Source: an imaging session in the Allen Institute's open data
# A thin band of cells in visual cortex fires for fast motion while most cells around it fall quiet

When slow stripes drifted past this mouse, some excitatory neurons answered at every depth sampled in the upper part of its primary visual cortex. When the stripes moved eight or fifteen times faster, the tissue split. Compared with a grey screen, firing dropped by three quarters in the top four planes and by almost nine tenths in the deepest. In between, about 210 µm below the surface, a few dozen otherwise quiet cells switched on and reported the direction of motion on trial after trial. When the fast stripes vanished, about a dozen other cells fired a burst.

This is one column of cortex, in one mouse, on one day. The band appeared twice, in blocks of trials half an hour apart, but other animals must show whether it is a general feature.

## The circuit and the experiment

Layer 2/3 of primary visual cortex receives input from layer 4, the main target of the visual thalamus, and sends its output to higher visual areas. It is often treated as one population. Yet its excitatory cells grade between three molecular types in overlapping upper, middle and lower tiers (Xie and colleagues, 2024, preprint), and their responsiveness and direction selectivity rise with depth (O'Herron and colleagues, 2020).

The mouse, a 16-week-old female, made the calcium indicator GCaMP6f in Cux2 cells, the excitatory neurons of layers 2/3 and 4. A two-photon microscope followed eight stacked planes, each 400 µm wide, from 85 to 260 µm deep, about 9.5 times a second for 63 minutes. They held 583 cell bodies, after likely double sightings were removed.

The mouse had no task and was free to run on a disc. It saw 1,093 drifting gratings, moving in eight directions, each lasting two seconds and followed by one second of grey. Two blocks varied contrast from 5% to 80% at a slow drift of 1 Hz (25 degrees of visual angle per second). Two others varied drift from 1 to 15 Hz at 80% contrast. Here "fast" means 8 or 15 Hz, which is 200 or 375 degrees per second; with only one stripe width, speed and flicker rate rose together. There were also 27 blank trials and six minutes of uninterrupted grey screen.

An "event" is a sharp rise of calcium in one cell, above the glow of the surrounding tissue. It probably marks a burst of spikes, so "silent" cells may still have fired single spikes. A cell is "tuned" if its events depended on which grating was shown more than they did with the trials shuffled. By that standard 59% of cells were tuned.

## The fast band

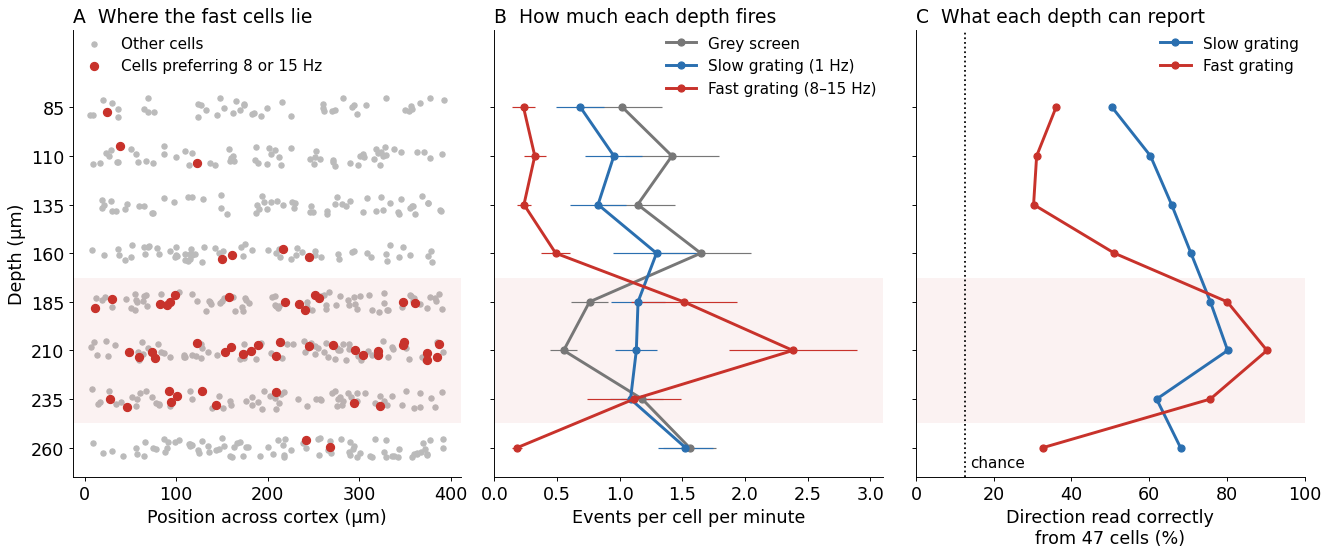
### 1. Cells that prefer fast motion cluster at one depth

Fifty-seven tuned cells responded best to a fast grating. Of these fast cells, 48 lay in the three planes from 185 to 235 µm, shaded in the figure. They made up 19% of the cells there and 25% at 210 µm, against 3% in the planes above and 2% in the plane below. Chance would produce so uneven a spread over the eight depths less than once in a million times. The band crossed the whole field and was roughly 50 µm thick at half its peak density, although planes 25 µm apart fix that width only loosely.

Total firing followed the same profile (panel B, with standard errors). Going from grey screen to fast gratings, the upper four planes fell from 1.33 to 0.33 events per cell per minute, and the deepest plane from 1.56 to 0.18. The 210 µm plane rose from 0.55 to 2.38. Slow gratings produced no such peak, although they too doubled that plane's unusually low resting rate.

The information about motion was concentrated too. From 47 cells at 210 µm, the direction of a fast grating could be read correctly on 90% of held-out trials. The same number of cells gave 30–36% in the top three planes and 33% in the deepest. That is above the 12.5% expected from guessing, though some of the signal may be light from neighbouring fibres. Slow gratings were also read best at 210 µm, on 80% of trials, but every depth reached about 50% or more.

The band did not come from poor visibility at depth. Cells at 260 µm were no noisier than those at 210 µm, and they reported the direction of slow gratings on 68% of trials. The band was present whether the mouse ran or sat, and its centre differed by only a few micrometres between the two blocks. The neuropil, the mesh of fibres between cell bodies, showed a similar profile. Compared with blank trials, fast gratings dimmed it by only 0.6% at 210 µm, against 2.5–3% at 110 and 260 µm.

A steady gradient with depth cannot produce a peak with silence on both sides, though the lower side rests on a single plane. My guess is that the fast cells are a distinct type in lower layer 2/3, or near its border with layer 4, supplied by inputs that follow rapid change. The layer borders were not measured here, and neither were the cells' genes or connections. A brief search of the literature turned up no description of such a band.

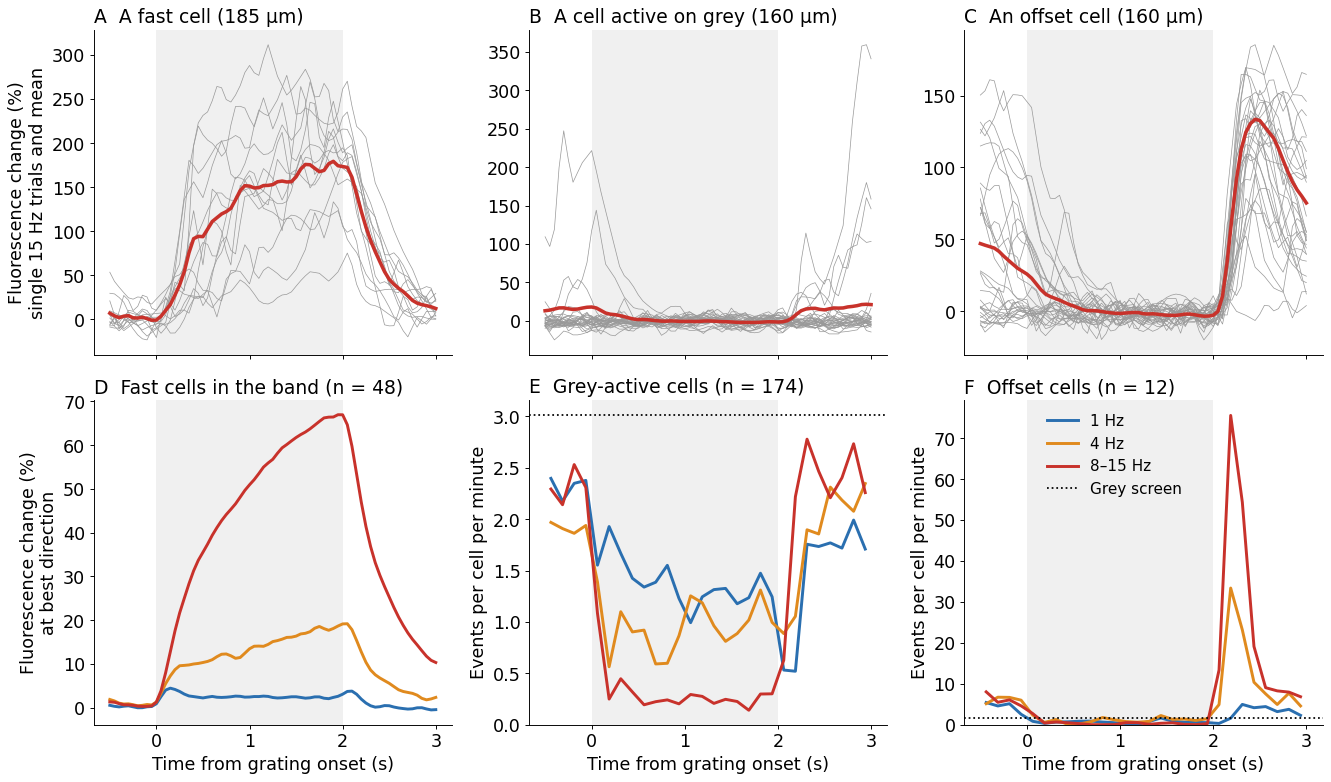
In this figure, shading marks the grating. The top row shows clear single examples; activity before time zero includes the tail of the previous trial. The bottom row shows group averages, with fast cells and offset cells left out of panel E.

### 2. Fast cells are quiet at rest and unusually dependable when driven

On grey screen, the band's fast cells gave only about one event every four minutes. Their best grating drew a response on a median of 60–80% of held-out trials, depending on how a response is counted, about three times as often as in other tuned cells. Their fluorescence kept climbing through the two seconds, which points to sustained firing (panels A and D).

Slow gratings barely reached them. Cells picked out in one block and measured in the other brightened by 3% at 1 Hz, 18% at 4 Hz, 55% at 8 Hz and 64% at 15 Hz. About half did best at 8 Hz and half at 15 Hz, the fastest drift tested. An experiment using only slow gratings would have ranked them as weak responders.

They were also selective, though no more so than other tuned cells. Their median direction index, where 1 means no response to the opposite direction, was 0.91 by events and about 0.6 by brightness. All eight directions were represented. So they were not simply detecting flicker or stray light from the screen. A small group carried most of the output: 46 cells that responded dependably in the first block produced 70% of all events during fast gratings in the second.

Five fast cells sometimes failed to switch off. They stayed bright for 8 to 21 seconds on 14 occasions, all in the blocks containing fast gratings. Some episodes spanned a run of fast gratings, but others carried on through slow ones and blanks. Five other cells had long episodes too. Strong mutual excitation or a self-sustaining membrane current could explain this. So could abnormal excitability, which occurs in some mice carrying this indicator gene (Steinmetz and colleagues, 2017). However, no more than about 4% of cells fired within the same 0.3 seconds, and the band remained without these cells.

Higher visual areas receive differently tuned inputs from primary visual cortex, with the anterolateral area getting especially direction-selective ones (Matsui and Ohki, 2013). That makes it a plausible target for the band, though this is only a guess.

## Silence and release

### 3. Fast motion shuts down the cells that are active at rest

About a third of the cells, 186, gave at least one event a minute on grey screen. These grey-active cells produced 84% of the resting activity. They averaged 3.0 events a minute, and 3.1 on the separate blank trials, so their high rate was not an accident of selection.

Strong slow gratings cut that rate to 1.3. Fast gratings cut it to 0.4, a fall of 87%. The drop was complete within about 0.2 seconds and lasted as long as the grating did (panel E). Of the 186 cells, 169 fell below half their resting rate. About two thirds did so during strong slow gratings, and only 59 during faint ones. Contrast thus did much of the silencing, and speed completed it. Suppression by fast motion was far more common than excitation.

It also reached into the band. Grey-active cells lying among the fast cells fell from 2.4 to 0.26 events a minute. The band is therefore a minority of driven cells among silenced neighbours.

The probable cause is broadly tuned inhibition, which only the fast cells receive enough excitation to overcome. Withdrawal of ongoing input is an alternative that calcium cannot rule out. One tempting idea is that the fast cells themselves recruit the inhibition, but there was no sign of it. Trials with more band activity had no deeper suppression (correlation 0.02). And the two directions that drove the band least, to about a quarter of its best response, silenced other cells just as well. With only two or three events per trial left among the grey-active cells, however, deeper suppression would be hard to see.

### 4. About a dozen cells announce that fast motion has stopped

Just after a 15 Hz grating ended, the population fired at 2.2 events per cell per minute, more than its average during any grating. Most cells merely returned towards their resting rate. The excess came largely from 12 offset cells, 2% of the population, which supplied 43% of the events after fast gratings. Eight lay above the band, two within it and two below. Half of them were also grey-active. At least as many other cells gave occasional offset responses.

The 12 cells were nearly silent during the grating and fired a median of 0.25 seconds after it ended (panels C and F). Their chance of firing grew steadily with the speed of what had just disappeared: 3% after 1 Hz, 7% after 2 Hz, 16% after 4 Hz, 29% after 8 Hz and 40% after 15 Hz. The most dependable answered 86% of fast offsets. Cells chosen from the first block alone showed the same rise in the second, from 6% to 39%. As a group they fired after all eight directions, although three had some preference. Their bursts mainly signal that something fast has ended.

Slow gratings ended in the opposite way. After a 1 Hz grating of 40% or 80% contrast, population firing dipped from 1.1 to 0.4 events a minute for about a fifth of a second.

The burst may be a rebound from inhibition, but silence alone does not produce it: strong slow gratings quietened these same cells just as much, and no burst followed. It could instead be an excitatory response to the change on the screen. As for the dip, my guess is that the vanishing of slow, clearly resolved stripes is itself a visual jolt that recruits fresh inhibition. Fast stripes may blur towards grey for most inputs, so that their ending brings no such jolt.

## Who fires, and when

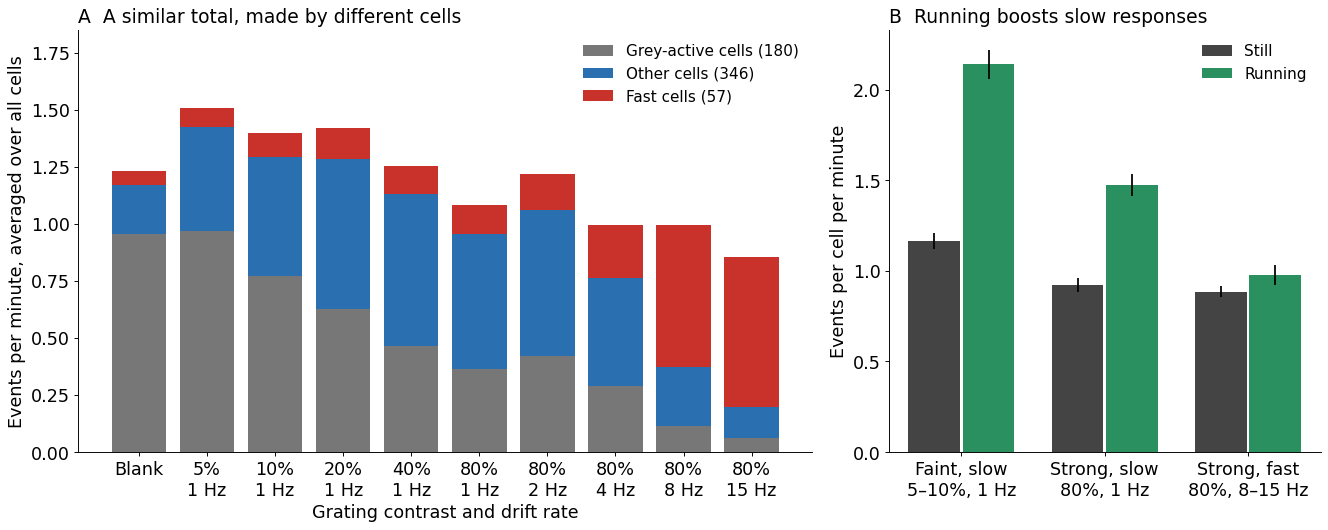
### 5. Gratings change which cells fire more than how often the population fires

No combination of contrast and speed moved the average event rate more than about 30% from the 1.23 per minute seen on blank trials. The range was 0.85 to 1.51. Beneath that total, the membership turned over almost completely (panel A, where six cells belonging to both groups are counted as fast). Grey-active cells supplied 78% of events on blank trials and 7% at 15 Hz, while the fast cells' share rose from 5% to 77%. Counts ignore the size and length of events, however. The summed calcium signal during strong slow gratings was only about half that on blank trials, so total spiking probably fell.

The highest rate came from the faintest grating, although it clearly exceeded the blank rate only when the mouse ran. Raising contrast from 5% to 80% lowered the rate from 1.51 to 1.08. Of 269 cells tuned within the contrast blocks, 36% preferred 5% or 10% contrast, and most of these were also grey-active. On held-out trials, they fired at least three times as often at 5% as at 80%. Faint gratings did excite them in their best direction. Averaged over directions, though, they fired nearly as often on blank trials, so much of the preference was suppression by strong gratings. More firing did not mean a clearer message: the whole population gave the correct direction on 63% of trials at 5% contrast and on 99% at 80%.

A preference for low contrast is already known in these cells (Millman and colleagues, 2020). That study found that VIP interneurons, which lift inhibition from excitatory cells, respond at low contrast, whereas inhibitory somatostatin interneurons respond at high contrast. The same switch could explain why the resting population here survives faint gratings and gives way to strong ones. No interneurons were recorded in this mouse.

### 6. Running amplifies slow responses but hardly changes fast ones

The mouse ran for 22% of the session, though hardly at all during the long grey screen. Running multiplied the population's event rate by 1.8 during faint gratings and by 1.6 during strong slow ones. During fast gratings the factor was 1.1, within the range of chance (panel B). This was not a drift over the hour, because slow and fast gratings mixed within the same blocks gave factors of 1.7 and 1.1. The band's fast cells responded to their best grating about equally in both states. Nor did running rescue the cells suppressed by fast gratings.

This is a little surprising, because running favours high temporal frequencies in the visual thalamus. The study reporting that did not find the same bias in its cortical sample, however (Aydın and colleagues, 2018). Perhaps running acts here by easing inhibition, which matters most for cells near threshold. Fast gratings would leave few such cells, having pushed most far below threshold and a few far above it. A ceiling on the fast cells' calcium signal could contribute as well, and arousal and eye movements cannot be separated from running here.

Running also dimmed the neuropil by about 4%, most strongly some 14 seconds later. By average brightness alone, 87% of cells would appear suppressed by running, although their overall event rate rose from 1.0 to 1.5 a minute. The slow dimming probably reflects widening blood vessels absorbing light, a known influence on this kind of imaging (Yogesh and colleagues, 2025). The suppression by fast gratings differs: it was quick, it removed discrete events, and it spared cells lying side by side with silenced ones.

### 7. Activity is sparse, and many apparently unresponsive cells are being suppressed

The median cell produced 0.62 events a minute, or 39 in the whole session. The busiest tenth produced 40% of the roughly 41,600 events, and a typical grating drew events from just 15 of the 583 cells. An isolated event typically raised fluorescence by 53% and fell to half in about 0.3 seconds. Events came in clusters. On grey screen, 36% of the intervals between a cell's events were shorter than two seconds, against 15% expected from steady random firing. This fits cells that sit well below threshold and are lifted above it for short spells.

The 41% of cells that were not tuned were of two kinds. Most, 147, gave fewer than 20 events, too few to reveal much of a preference. The other 90 were active but had no detectable favourite grating. Vision still controlled them: their rate fell from 1.25 events a minute on grey to 0.19 during fast gratings.

Counting small, graded changes in fluorescence raises the share of stimulus-dependent cells from 59% to 85%, though some of that may be light from neighbouring fibres. Only about 10% showed no dependence on the stimulus by any measure tried. They may need patterns that were never shown.

## What this column suggests

Averaged over all its cells, this patch of cortex fires little more to gratings than to grey, and often less. Taken cell by cell, it hands activity from one group to another. A resting population carries grey screens and faint patterns. Strong contrast weakens that population, and fast motion all but silences it while engaging a thin sheet of dependable, direction-selective cells. The end of the motion triggers a third, very small group, partly drawn from the resting one. A recording confined to 135 µm would have concluded that fast motion suppresses layer 2/3, and one at 210 µm that it is the most effective stimulus. The next test is whether the band appears in other mice, and whether its cells share a molecular identity or a target.

